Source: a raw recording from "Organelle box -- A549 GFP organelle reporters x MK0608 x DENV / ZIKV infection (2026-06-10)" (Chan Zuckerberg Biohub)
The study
Live A549 human lung adenocarcinoma cells, each well carrying one GFP organelle marker (SEC61B, TOMM20 or G3BP1) and one mCherry virus reporter, are filmed with or without dengue or Zika virus, and with MK-0608 (an inhibitor of viral genome replication) or its solvent DMSO.

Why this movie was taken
It is one field of the uninfected, DMSO (vehicle) control, well 012; other movies with this marker show uninfected cells with 30 µM MK-0608 and Zika-infected cells with either treatment. Top left: GFP-SEC61B (endoplasmic reticulum), maximum projection that may not span the whole cell depth. Top right: label-free phase, one plane. Bottom left: mCherry pAL17, a ZIKV translocation sensor; from general knowledge, such sensors are anchored in the endoplasmic reticulum and enter the nucleus once cut by viral protease. Bottom right: merge, GFP green, mCherry magenta. Spinning-disk confocal, 0.352 µm per pixel. Four frames, 0, 6, 12 and 18 h after the first; cells can move, divide or detach unseen between them. Contrast is fixed, gamma 0.7; bright parts can saturate. Bleaching, drift and focus are uncorrected. The field was not chosen for what it shows and may be uneventful.

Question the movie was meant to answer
Without virus or drug, how do the cells, the SEC61B signal and the sensor's location look over 18 h, and does anything change?

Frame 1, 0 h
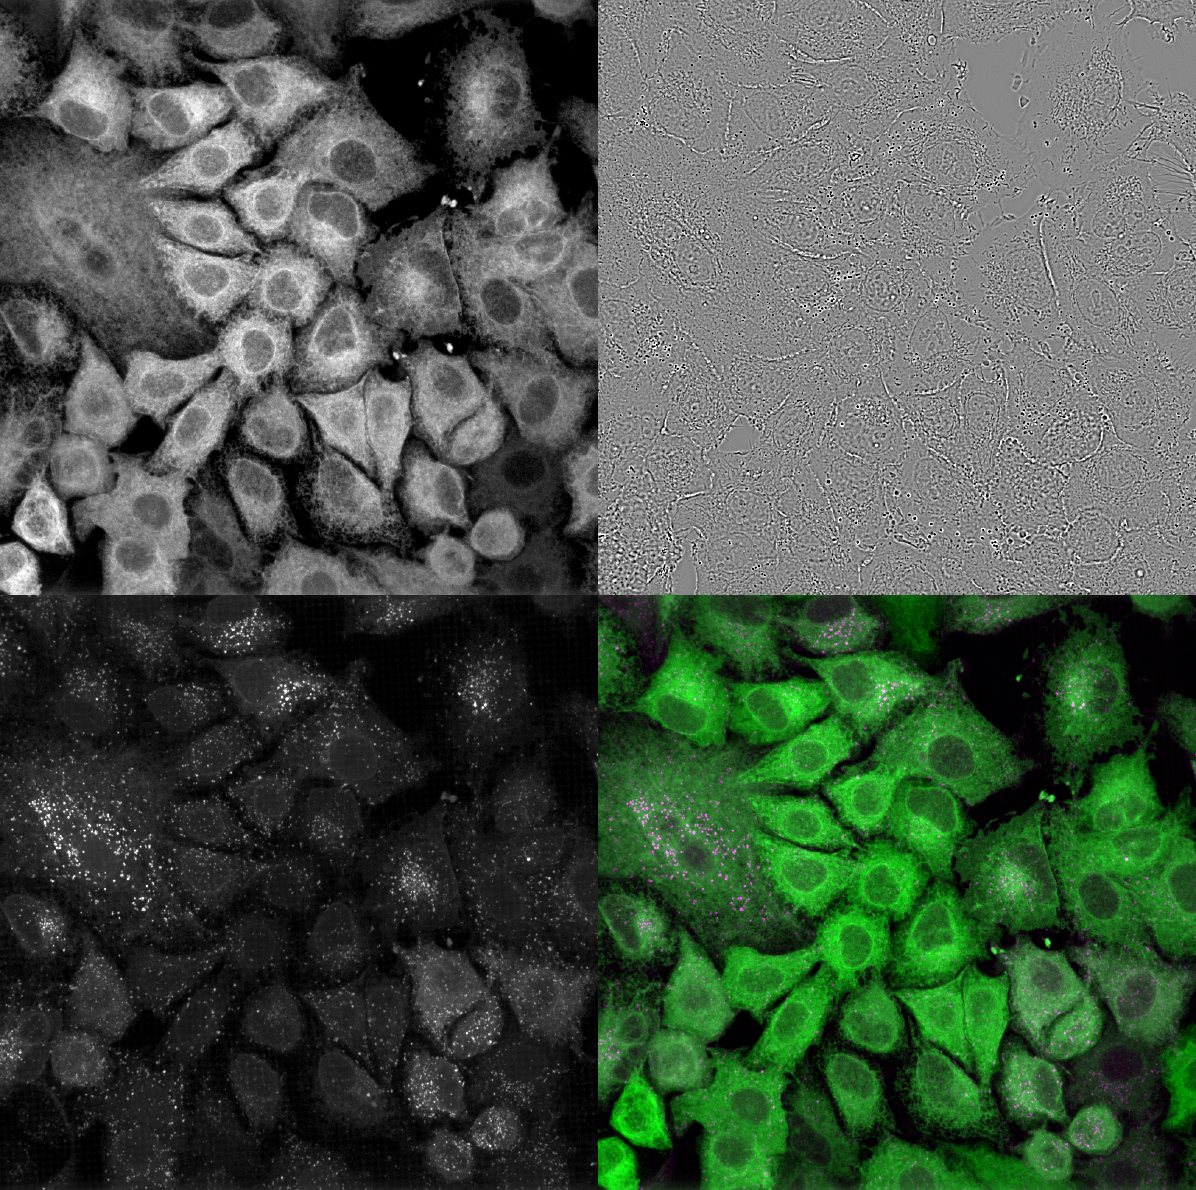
These A549 cells are lung epithelial tumour cells growing as a nearly confluent sheet, and their endoplasmic reticulum (ER) is what a flavivirus would take over. SEC61B is a tail-anchored subunit of the translocon, the channel through which new proteins enter the ER, so its GFP tag outlines the ER and the nuclear envelope continuous with it. From other work, Zika virus makes its polyprotein at this membrane and remodels it into replication sites; in a similar ER-anchored sensor, viral protease releases a fluorescent protein that then enters the nucleus, which does not happen in uninfected cells (PMC9640912). With neither virus nor drug, this well tests how stable the ER and sensor are on their own.

The cells look healthy at the start, bordering a cell-free gap; bare ground is about a tenth of the field. SEC61B fills the cytoplasm as a fine network, thinning toward spread edges, and rims dark nuclei. A few cells, including an isolated one in the gap, already gather dense SEC61B beside the nucleus. Expression varies widely, and one very large, flat cell has dim ER, probably because it is spread thin, with two nuclei partly veiled by ER. The sensor is weak and mainly cytoplasmic, faintly rimming some nuclei as an ER-tethered protein should, with no nucleus clearly brighter than its surroundings. It also forms bright puncta, often clustered near the nucleus and abundant in the giant cell; these are probably lysosomes, where mCherry keeps fluorescing (PMC3931630), though sensor aggregates are possible. A few rounded cells could be entering division or loosely attached.

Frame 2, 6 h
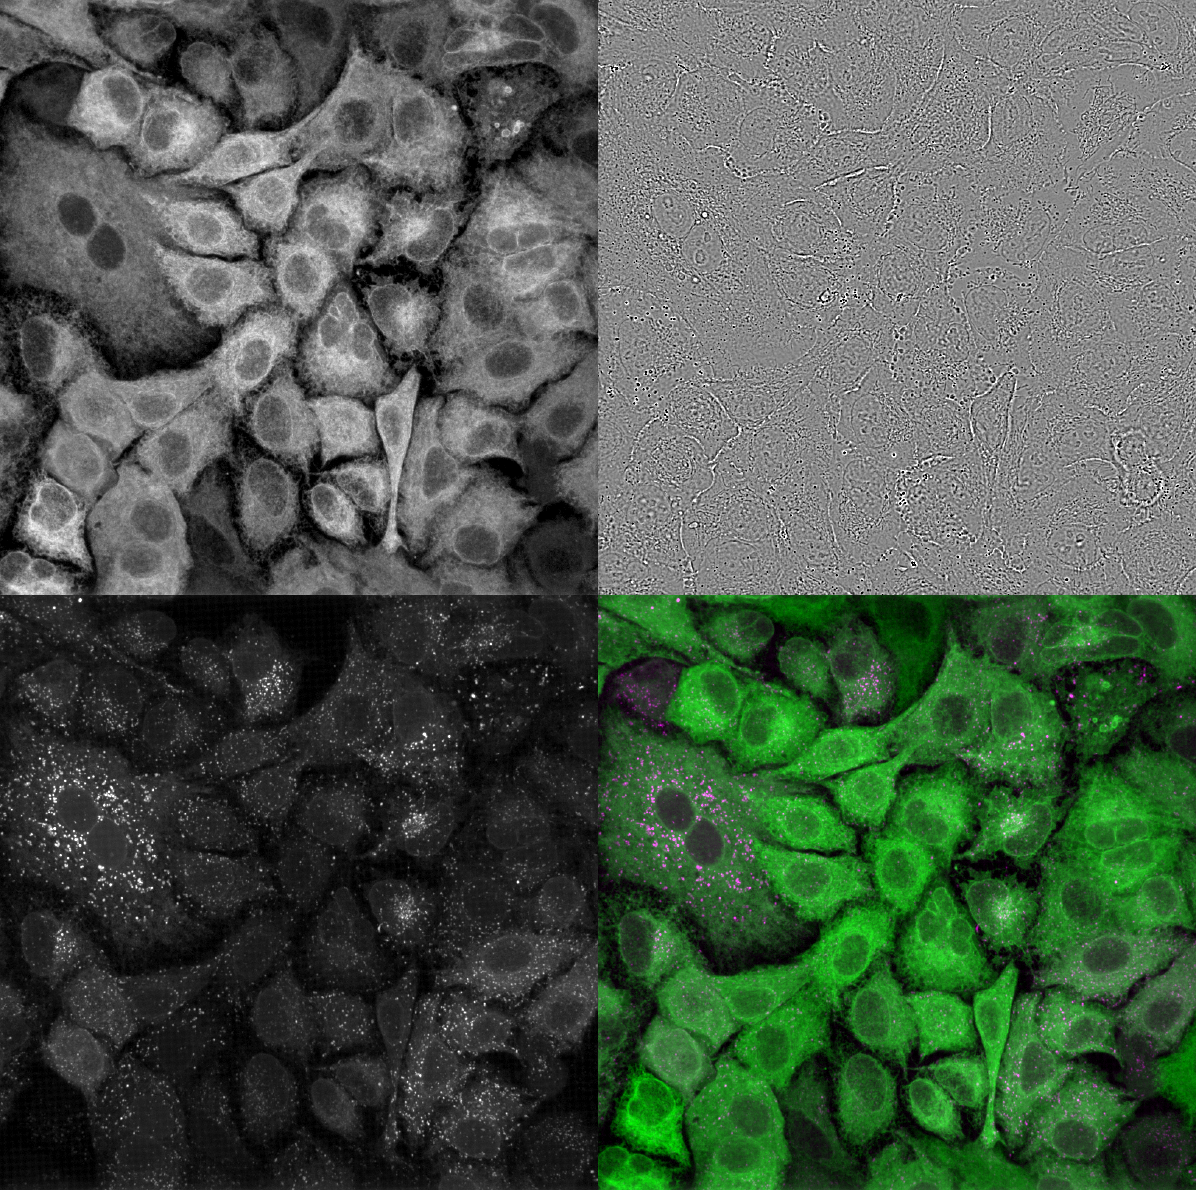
The uninfected sheet keeps remodelling itself while the sensor stays uncut. Cells have migrated and spread, cutting bare ground from about 10% to 2% of the field, and the rounded cells low in the field are no longer evident there, probably having flattened or moved. Below the lobed-nucleus cell, two small cells now fill the place of one broader cell and are probably daughters of an unseen division. Nearby, a dimly labelled cell appears rounded into two joined lobes in phase, possibly dividing. Two other neighbours with dense SEC61B and tight sensor clusters lie near where one broad cell sat, but each carries about 70% of that cell's puncta signal, so a migrating neighbour fits at least as well as division.

The giant cell is clearly binucleate, consistent with failed cytokinesis, and keeps its sensor puncta around both nuclei. The central cell has a lobed or multiple nucleus outlined by SEC61B, and a cell beyond the former gap curves several nuclei or lobes around dense SEC61B and a sensor cluster. One cell in the former gap has dim ER, no nucleus that can be made out, and bright SEC61B rings about 2-3 µm across, perhaps membrane whorls or swollen ER in a stressed cell. Without virus, these are background variation.

Sensor puncta persist, and no nucleus clearly outshines its cytoplasm.

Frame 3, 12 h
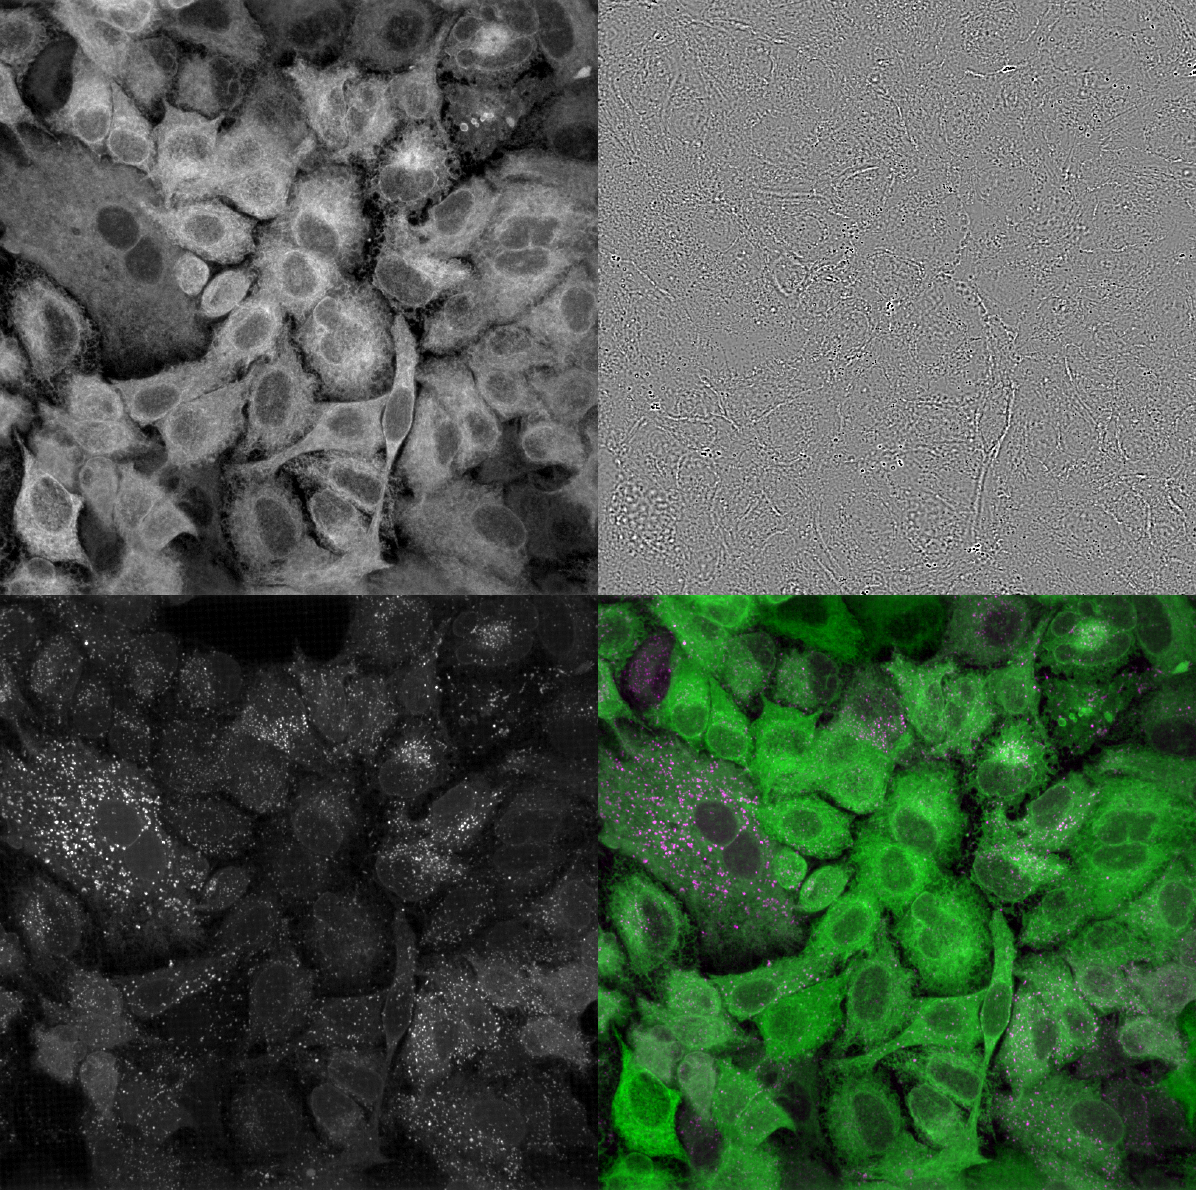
The uninfected sheet is still turning over and crawling, with no sign that the sensor is being cut. The clearest probable division is of a cell unusually bright in diffuse sensor: two equally bright, smaller cells now lie in its place, each with about 60% of its total sensor signal, as expected if its contents were shared. Beside the giant cell, two small, compact cells also lie about where one larger cell sat at 6 h. They are probably daughters too, though a migrating newcomer is possible. Below the lobed-nucleus cell, a once blocky cell has stretched out a long process, consistent with migration.

The giant cell keeps both nuclei, but they now lie about 14 µm nearer its small neighbours, leaving the sensor puncta weighted to the opposite side. The nuclei or the whole cell body probably shifted past the puncta, though transport of lysosome-like organelles could add to this. The ring-bearing cell and its rings are still present, so the rings can last for hours, but its ER stays dim and no nucleus can be made out. The multilobed or multinucleate cell beyond the former gap has become more compact, its nuclei still wrapped around a dense SEC61B and sensor cluster, probably near the centrosome.

Elsewhere SEC61B remains a fine network, and no nucleus clearly outshines its cytoplasm in the sensor.

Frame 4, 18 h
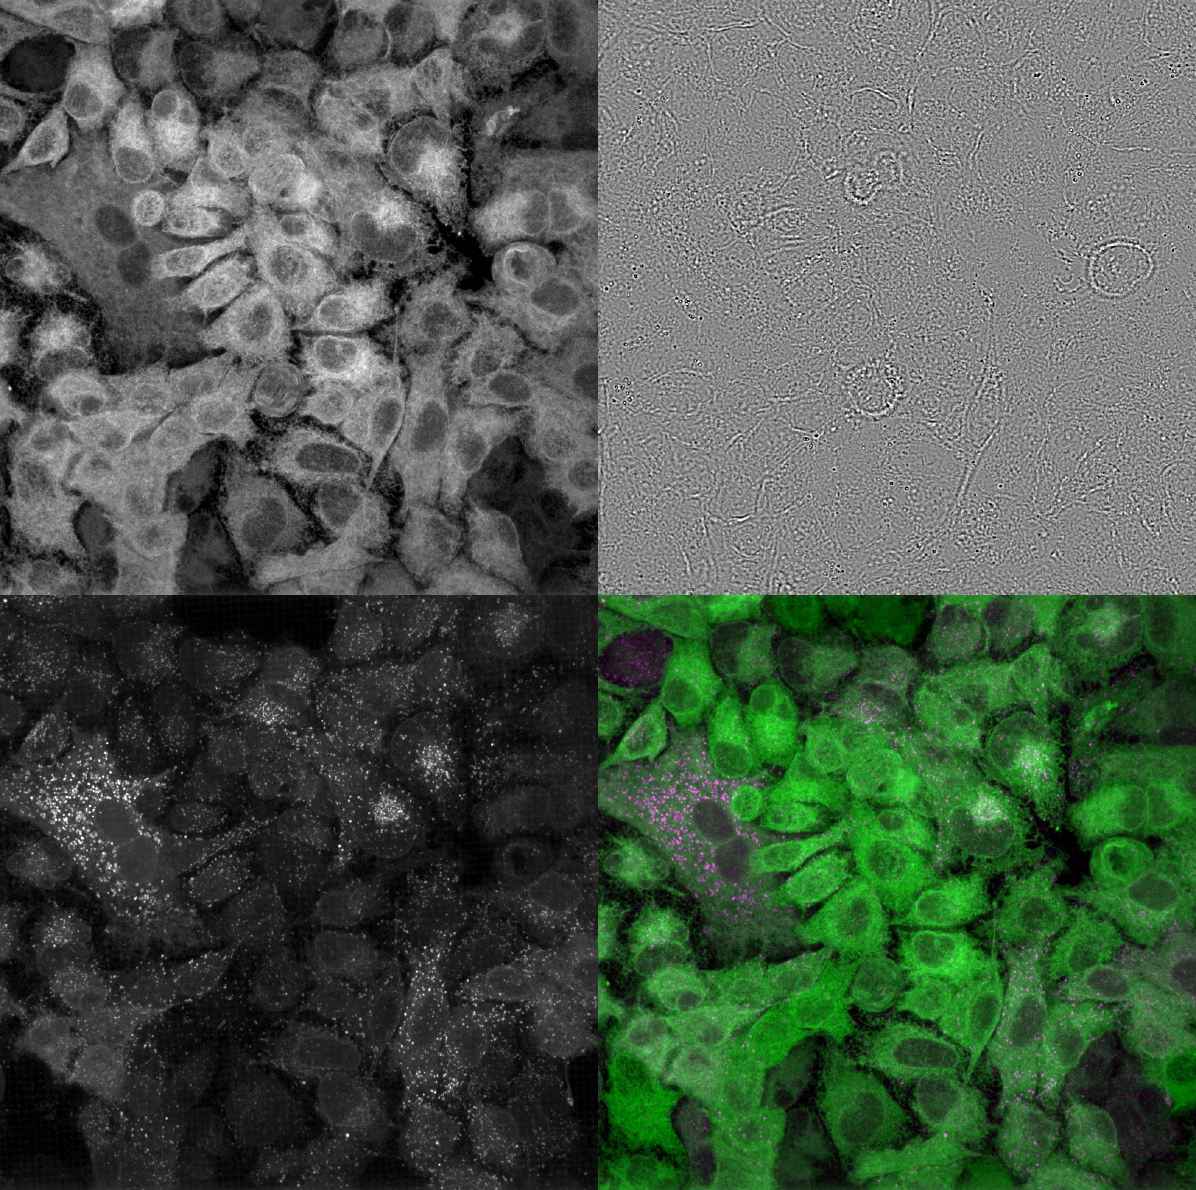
Crowding and cell rounding now mark this uninfected sheet, with at least one cell probably caught in mitosis. At the edge of a newly opened gap, a rounded cell about 20 µm across has SEC61B wrapped in concentric layers around a core nearly free of both SEC61B and sensor. This fits mitosis, when ER is packed outside a membrane-free zone holding the spindle and chromosomes (PMC9066052). A second rounded cell, below the central cluster, has curved SEC61B sheets around no clear nucleus; it may also be dividing, but loosening or dying cells can round too. Where the broad and lobed-nucleus cells lay at 12 h, smaller cells now pack together and wedge against or over the giant cell's edge, probably through both division and migration. The two compact cells there seem to have spread and elongated, as daughters do after division.

The giant cell keeps both nuclei and its sensor puncta, now more densely packed on one side of them. Two neighbours carry tight sensor clusters within dense SEC61B, consistent with organelles gathering at the centrosome.

In the apparent ring-bearing cell, which is now squeezed between neighbours, the separate rings have given way to an elongated clump that is still partly ring-like.

No nucleus clearly outshines its cytoplasm in the sensor. Over 18 h the cells rearranged extensively without evident sensor cleavage or sheet-wide ER remodelling.

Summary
SEC61B belongs to the translocon that feeds new proteins into the ER, so its GFP tag shows the membrane a flavivirus would remodel. The sensor, probably tethered to that membrane, should reach the nucleus only after viral protease cuts it. Without virus, the ER and sensor kept their general arrangement while the cells rearranged. At 0 h a nearly confluent sheet bordered a cell-free gap; migrating and spreading cells cut bare ground from about 10% to 2% of the field by 6 h. Small paired cells appeared where single cells had been by 6 and 12 h, most convincingly two sensor-bright cells at 12 h that seem to have shared one cell's sensor. By 18 h smaller cells crowded the giant binucleate cell's edge, several cells had rounded, one of them probably in mitosis, and a new gap had opened. SEC61B stayed a fine network with nuclear rims in most cells, with dense patches beside some nuclei from 0 h onward. Sensor puncta, probably in lysosomes, persisted and shifted within cells. One cell with unusual ER rings at 6 and 12 h had a partly ring-like clump by 18 h.

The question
Largely answered for this field. All four frames show a viable, moving sheet, SEC61B mostly in a fine network, and a weak cytoplasmic sensor with puncta. In the roughly ten nuclei per frame that could be measured, the diffuse sensor stayed at about 0.7-0.8 of the level just outside the nucleus. The same measurement in a Zika-infected, DMSO-treated field of this dataset rose from 0.8 to about 1.1, 2.5 and 4.9 at 6, 12 and 18 h, and compact bright SEC61B masses appeared there. Clear nuclear entry would therefore have been seen here, though slight leakage could be missed. The main change is cellular: gap closure by 6 h, probable divisions throughout, then crowding and rounding, clearest at 18 h. Six-hour gaps hide divisions and deaths. One uninfected field cannot establish how common dense ER patches or rings are, or test MK-0608 or its solvent.

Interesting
1. The giant cell has two nuclei from 0 h and abundant sensor puncta throughout. Between 6 and 12 h its nuclei moved about 14 µm toward its small neighbours, leaving the puncta mostly on the other side. It may have failed cytokinesis and accumulated poorly degraded mCherry. The two nuclei and their shift are clear; the cause and the puncta's identity are guesses. A lysosomal dye, LAMP1 staining and frequent imaging from its birth would test both.

2. Sensor clusters coincide with dense SEC61B, sometimes beside or among lobed or multiple nuclei (0 to 18 h). Organelles may gather at the centrosome, and such patches could be mistaken for the perinuclear ER masses that flaviviruses build (PMC10754076). Colocalization is fairly clear, though projection may exaggerate it; centrosomal gathering is uncertain. Pericentrin staining, z-stacks and brief microtubule depolymerization would help.

3. One cell's SEC61B rings at 6 and 12 h become a clump by 18 h, and no nucleus can be made out in it. The rings could be membrane whorls, swollen ER or an overexpression effect, and the cell may be dying. The shape change is fairly clear, its cause unknown, and the cell's identity across frames is likely but not certain. A nuclear dye, correlative electron microscopy, ER-stress reporters and endogenous SEC61B tagging would separate these.

